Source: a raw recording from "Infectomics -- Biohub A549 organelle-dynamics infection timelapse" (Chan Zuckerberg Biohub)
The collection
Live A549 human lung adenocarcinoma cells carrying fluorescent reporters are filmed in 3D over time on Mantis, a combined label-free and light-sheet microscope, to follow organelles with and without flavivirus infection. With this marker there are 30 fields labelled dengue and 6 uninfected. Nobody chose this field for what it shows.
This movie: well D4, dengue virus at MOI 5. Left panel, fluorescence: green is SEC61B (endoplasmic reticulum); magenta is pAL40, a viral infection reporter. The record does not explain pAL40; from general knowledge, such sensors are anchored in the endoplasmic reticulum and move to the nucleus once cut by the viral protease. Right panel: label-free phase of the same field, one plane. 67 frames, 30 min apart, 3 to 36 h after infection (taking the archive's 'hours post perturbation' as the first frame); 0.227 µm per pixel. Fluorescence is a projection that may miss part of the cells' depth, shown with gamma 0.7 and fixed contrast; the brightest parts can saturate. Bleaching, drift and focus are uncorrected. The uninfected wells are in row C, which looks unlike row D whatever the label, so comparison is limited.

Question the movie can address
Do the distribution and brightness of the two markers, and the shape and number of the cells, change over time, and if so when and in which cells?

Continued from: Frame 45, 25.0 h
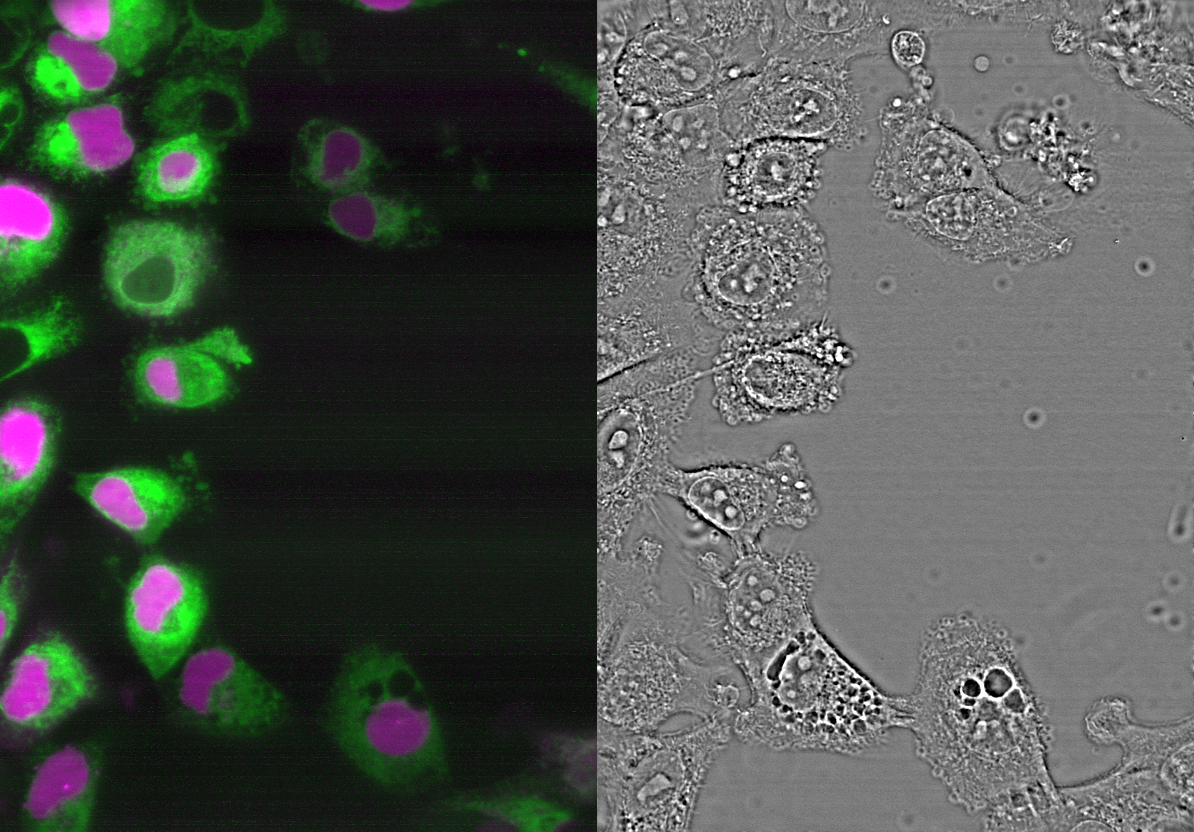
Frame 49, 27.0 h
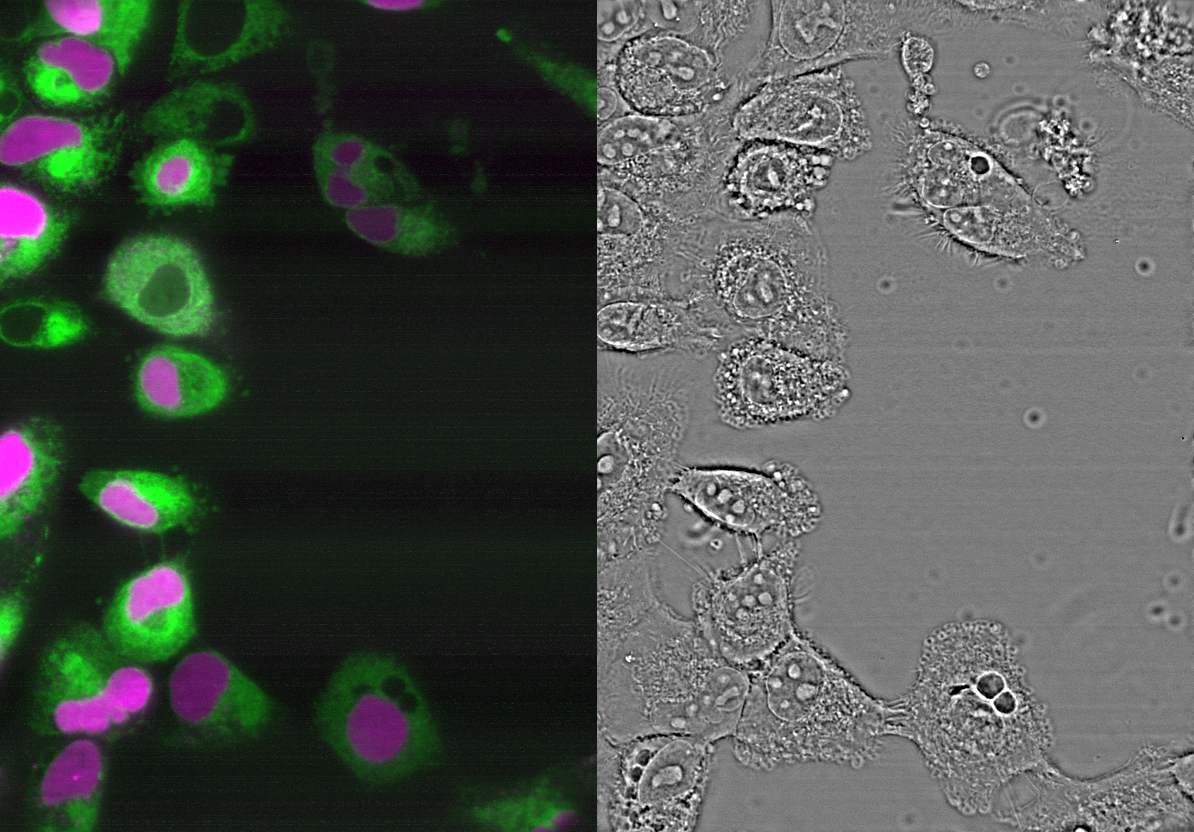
The heavily vacuolated colony-edge cell recovers, so its swelling was reversible rather than a step toward death. Its vacuoles are abundant at 25.5 h, fewer and smaller by 26.5 h and nearly gone by 27.0 h, while its indented nucleus fills out to an oval and its mottled SEC61B evens out. A neighbour at the bottom left fills with vacuoles in turn from 25.5 h. Shrinkage or fusion of macropinosomes or endosomes probably explains the recovery, though ER swelling that resolves isn't excluded. Nuclear pAL40 persists in both cells, which weakens vacuolation as a sign of advancing viral damage.

The strongly pAL40-positive cell between them, just out of its mitotic rounding, respreads as its compact nucleus stretches into a dumbbell beside dense SEC61B. Since it held two nuclei before rounding, incomplete chromosome separation is a likely cause; cytoskeletal forces or ER crowding could add to it. The upper daughter of the dim pair, also newly divided, becomes bilobed too, so lobing isn't specific to strong protease signal. That daughter gains a vacuole too.

The ER-filled fan and its thread disappear between 26.5 and 27.0 h, probably by rapid retraction into the parent cell. No further nucleus clearly gains pAL40.

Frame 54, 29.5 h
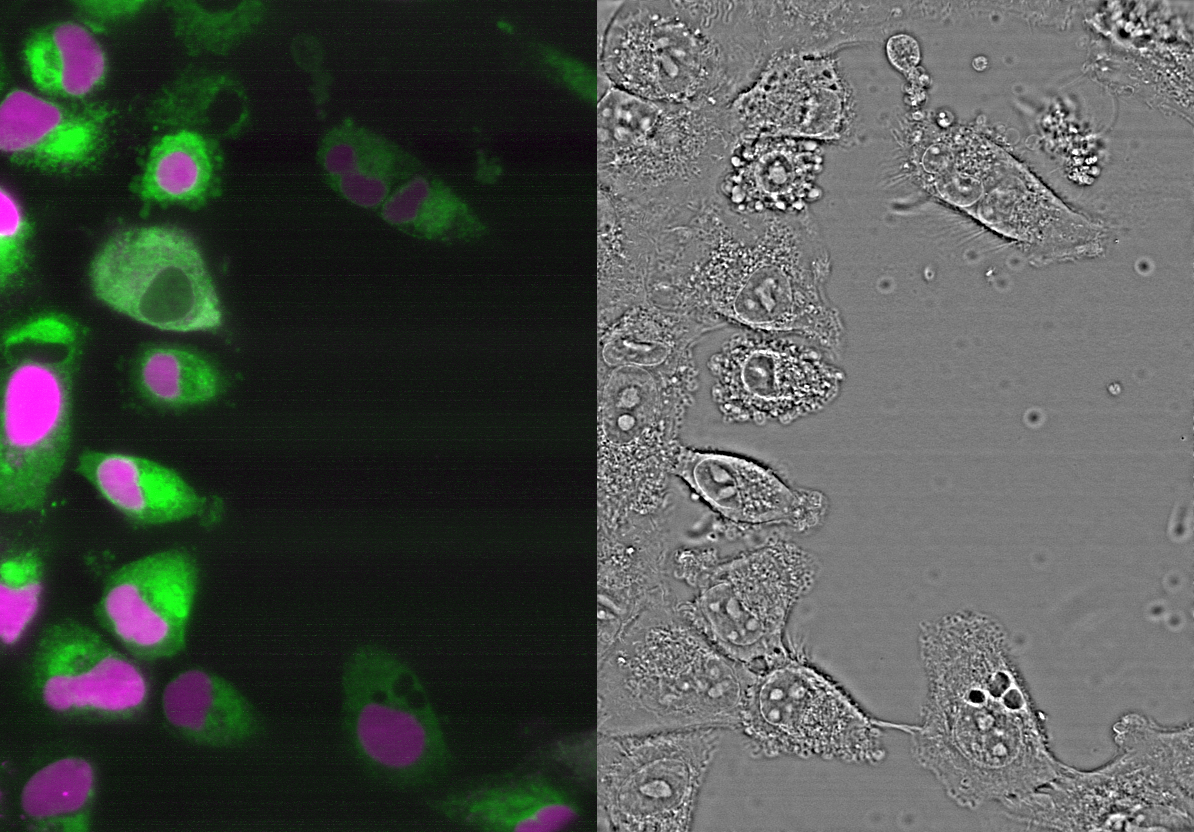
Cell position clearly shapes the perinuclear ER. A small SEC61B-rich cell on the left keeps a dense SEC61B cap. As a brightly pAL40-positive neighbour moves in from the field edge, the cap swings from the open-substrate side to the top of the nucleus, which is squeezed flat between cap and neighbour by 29.5 h. Polarity and crowding can therefore move a cap. This cell shows no pAL40 in cytoplasm or nucleus, so it probably carries no reporter and its infection cannot be read; its cap doesn't rule out viral remodelling. In other work, perinuclear ER signal rises together with a nuclear dengue protease reporter (PMC9640912). Here the link is loose, because the neighbour with the strongest nuclear pAL40 has a spread-out ER.

The large cell among the ER-bright group shows mixed SEC61B and pAL40 in its cytoplasm with a dark nucleus, so it probably carries uncleaved reporter. That supports cleavage, not simple leakage, in its bright neighbours.

The dumbbell nucleus broadens and the dim upper daughter loses its vacuole, so neither change is clearly progressive damage. The colony-edge cell and the vacuolated cell draw apart, leaving one thin tether. Blebbing continues without visible death.

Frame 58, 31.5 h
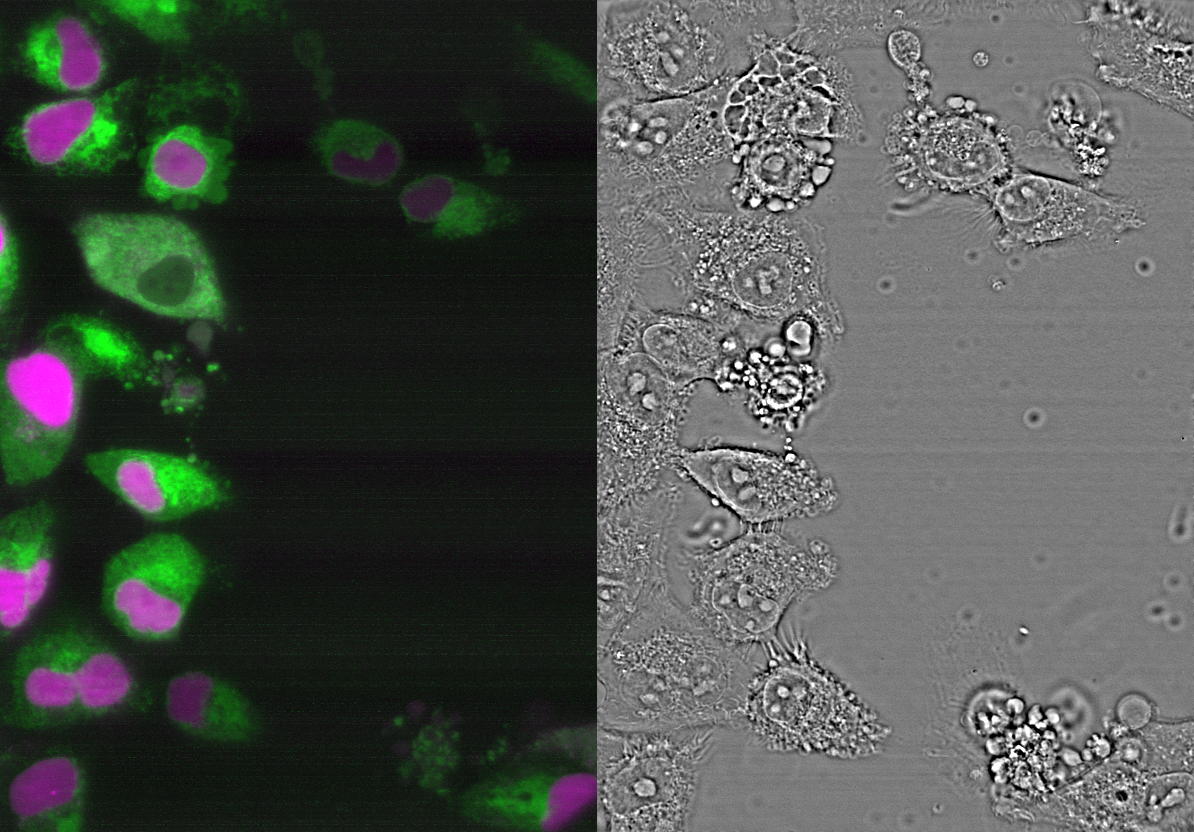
Two cells with nuclear pAL40 die within an hour of each other, which adds weight to a link between probable viral protease and death. The vacuolated bottom cell, whose nuclear signal rose from about 13 h, is spread at 29.5 h, collapsed and blebbing by 30.0 h and in fragments by 30.5 h. A blebbing cell in the ER-bright group shrinks by 30.5 h, then breaks up by 31.0 h, with SEC61B in small bodies. Its pAL40-marked nucleus shrinks and dims, and a smooth, ER-poor bleb swells out. Apoptosis followed by membrane leakage probably explains this. Dengue could be the trigger, but cells with the strongest nuclear pAL40 survive, and the deaths at 9 and 11 h lacked the signal.

The SEC61B-capped cell swings its cap toward the space left by the dead cell and extends there, so polarity helps place the cap, whatever packed the ER. A pAL40-poor cell at the top fills with large vacuoles, so vacuolation still doesn't track protease signal. The dim paired daughters draw apart, the upper one rounding and blebbing.

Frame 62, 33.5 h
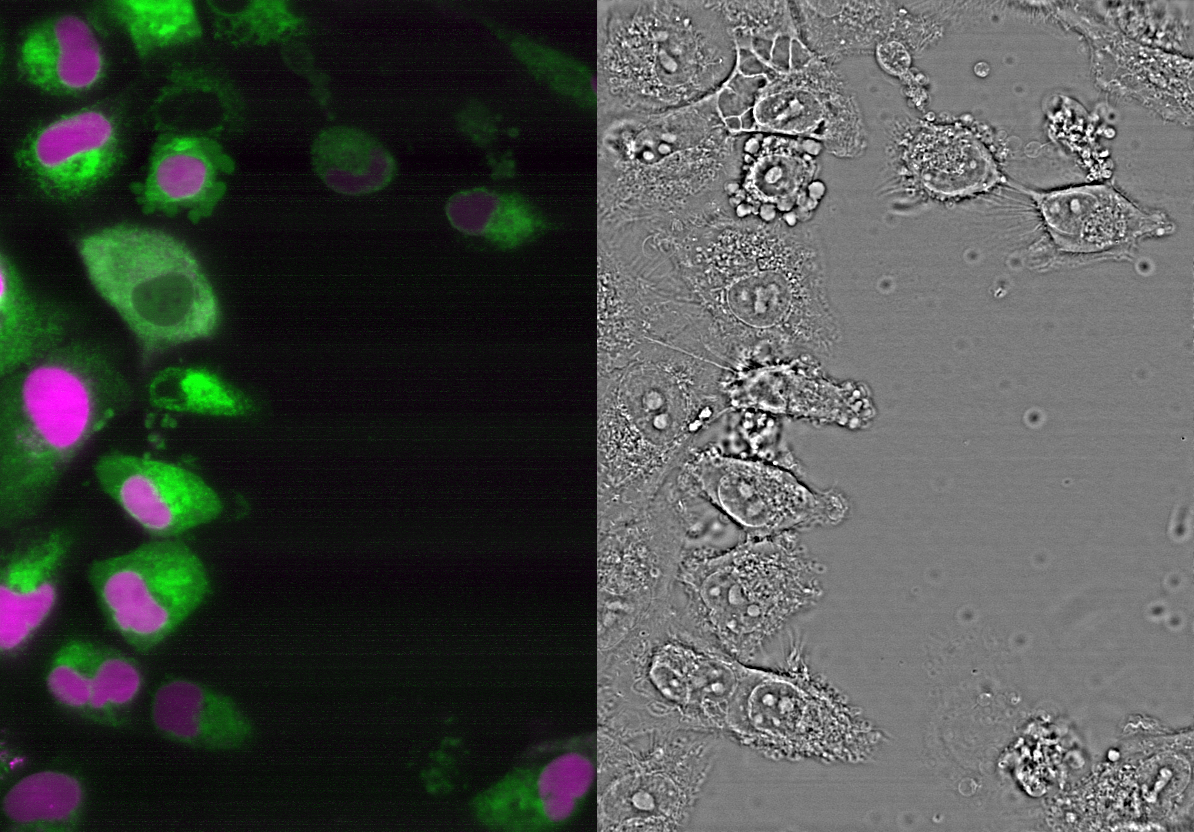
Colony-edge cells are now closing the gap left by the dead cell. The SEC61B-capped cell crawls into it with its ER-rich cytoplasm leading toward open substrate and its nucleus behind, now clear of its bright neighbour. The cap keeps facing the front, as polarity predicts; with no pAL40 in the cell to report protease, infection could still have helped pack the ER. By 33.5 h the nucleus is smaller in outline, probably compressed or reoriented as the cell narrows.

The corpse loses its ER-poor bleb and remaining pAL40-marked nucleus by about 32.5 h, leaving small SEC61B-ringed bodies. Membrane rupture and loss of soluble contents could explain this; clearance by neighbours isn't shown.

The cell with the dumbbell nucleus contracts abruptly between 33.0 and 33.5 h, gathering SEC61B above its nuclear lobes. Its nuclear pAL40 has fallen to about half its level at 27.5 h, through dilution, turnover or bleaching. Migration, early mitosis and early death remain possible. The top cell's vacuoles become fewer and larger, perhaps by fusion. The dim daughters separate further, leaving a thin tether, and their nuclear pAL40 doesn't clearly rise.

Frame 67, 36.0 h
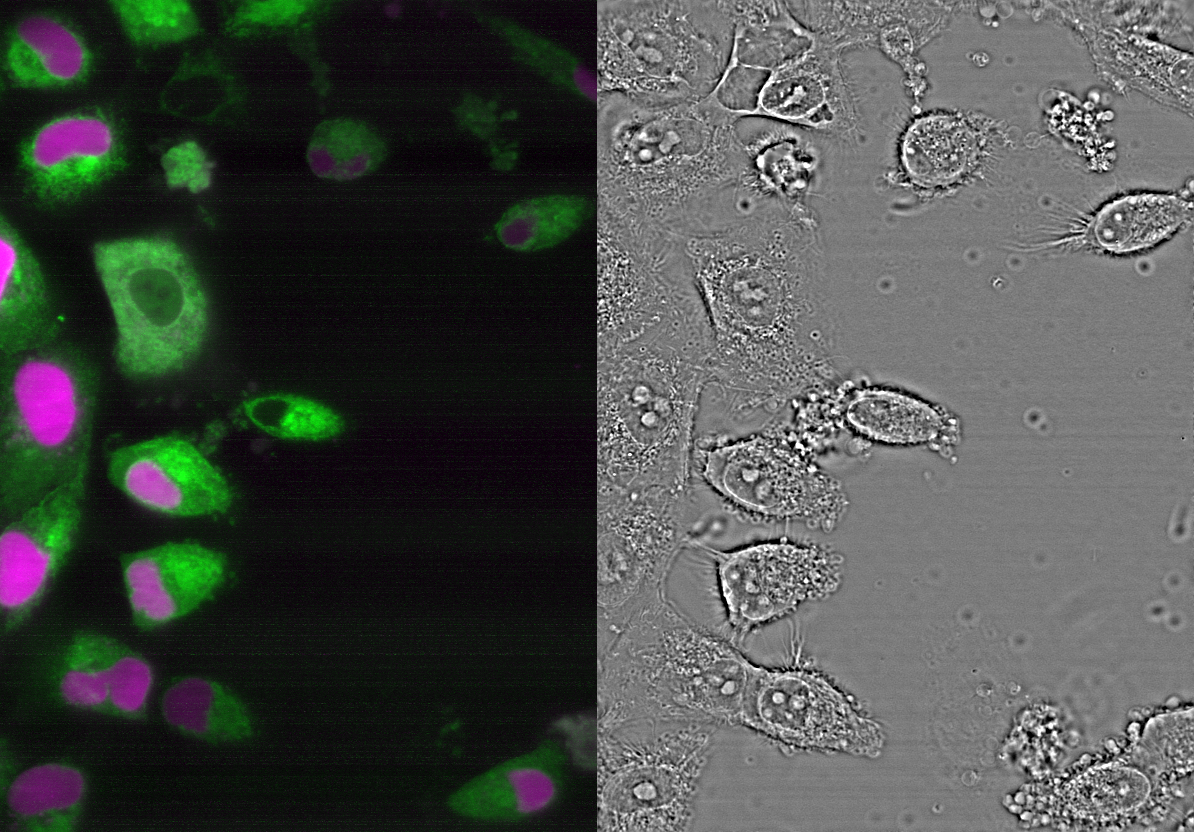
Another cell with nuclear pAL40 dies, adding to the late deaths that follow probable viral protease activity. The blebbing uppermost ER-bright daughter, below the vacuolated top cell, keeps a compact, pAL40-marked nucleus through 35.0 h. By 35.5 h it is a shrunken mass in which faint pAL40 and SEC61B mix, probably because apoptosis has broken down its nuclear boundary. Dengue may contribute, but the cells with the strongest nuclear pAL40 survive to 36 h.

The cell with the dumbbell nucleus flattens again by about 35 h and keeps two lobes to the end, so the contraction was probably part of movement or crowding, not mitosis or death. The SEC61B-capped cell crawls past the colony edge with ER leading and its nucleus trailing, and debris lies along its rear. The dim daughters lose their tether by 35.0 h.

The large cell, sister of the one that just died, still holds pAL40 outside its nucleus. Protease activity thus remains probable but uneven, with no general ER collapse by 36 h.

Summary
Dengue translates its polyprotein at the ER, where NS2B-NS3 probably cuts pAL40 and releases a fragment into the nucleus. At 3 h, A549 cells have a reticular SEC61B network, with pAL40 in the ER, in puncta and dimly in nuclei. Mitoses from 4.5 to 7.5 h show that this nuclear pool refills after division, so low nuclear signal is only a baseline.

From about 9 h, pAL40 intensifies in one nucleus after another and thins in the cytoplasm, as cleavage predicts. The rise starts at about 9 to 13 h depending on the cell, close to the start at about 8 h of a similar dengue reporter in other cells (PMC9640912). Some neighbours stay dim or negative. Probably infected cells keep migrating, and several divide (20.5, 22.5 and probably 24.5 h).

SEC61B gathers beside many nuclei from about 16 h, as flaviviruses including dengue do in other work (PMC10754076). One cap swings with its cell's direction, so polarity and crowding contribute; that cell carries no reporter, so its infection is unknown. Deaths at about 9 and 11 h lack a clear nuclear signal; those at about 22, 30, 31 and 35.5 h follow it, the first less certainly. ER organisation persists in survivors to 36 h.

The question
Partly answered. pAL40 clearly redistributes: nuclei are dim at 3.0 and 7.5 h, several are bright at 15.0 h, and more by 25.0 h, mainly along the left colony edge and in some ER-bright cells. The large ER-bright cell keeps pAL40 outside its nucleus to 36 h, and the open-substrate lineage stays dim. A D3 field labelled dengue shows the same nuclear rise. A C2 uninfected field and a D2 field that may be uninfected show no sustained general rise, so imaging alone doesn't produce it. SEC61B becomes more perinuclear in many cells; reporter-less cells gather ER in D3 but keep an even mesh in D2, so viral remodelling remains plausible alongside polarity. Divisions and deaths alter the cells present, while migration across the field edges prevents a true count. Infection was not measured independently, the reporter's mechanism is inferred and the wells' labels are doubtful, so dengue as the cause remains probable.

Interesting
1. Two sisters in the ER-bright group, born at about 5.5 h, diverge. One gains nuclear pAL40 from about 11 h and dies at 35.5 h; the other keeps pAL40 in its cytoplasm and survives. A cousin with the signal dies at 31 h. Protease or infection may promote death, but brighter cells elsewhere survive. Confidence is high for the divergence, low for the cause. Lineage tracking with NS3 or double-stranded RNA staining, plus protease and caspase inhibitors, would test this.

2. The colony-edge cell fills with vacuoles at 24–25 h and nearly clears them by 27 h, with nuclear pAL40 throughout; a bottom-left neighbour vacuolates from 25.5 h. Macropinosome or endosome swelling is my guess. Reversal is clear; origin is uncertain. Dextran uptake, Rab5/LAMP1 markers and PIKfyve activity measurements in infected and uninfected cells would help.

3. Detected cytoplasmic pAL40 puncta roughly halve between 3 and 15 h and are rare by 36 h. They also fall by 15 h in the C2 and D2 fields without a general nuclear rise, so the loss is not a sign of infection and the puncta are unlikely to be the main source of nuclear signal. Lysosomal turnover of reporter or bleaching could explain it. LAMP1 labelling, lysosomal inhibitors and a cleavage-resistant reporter would test it.

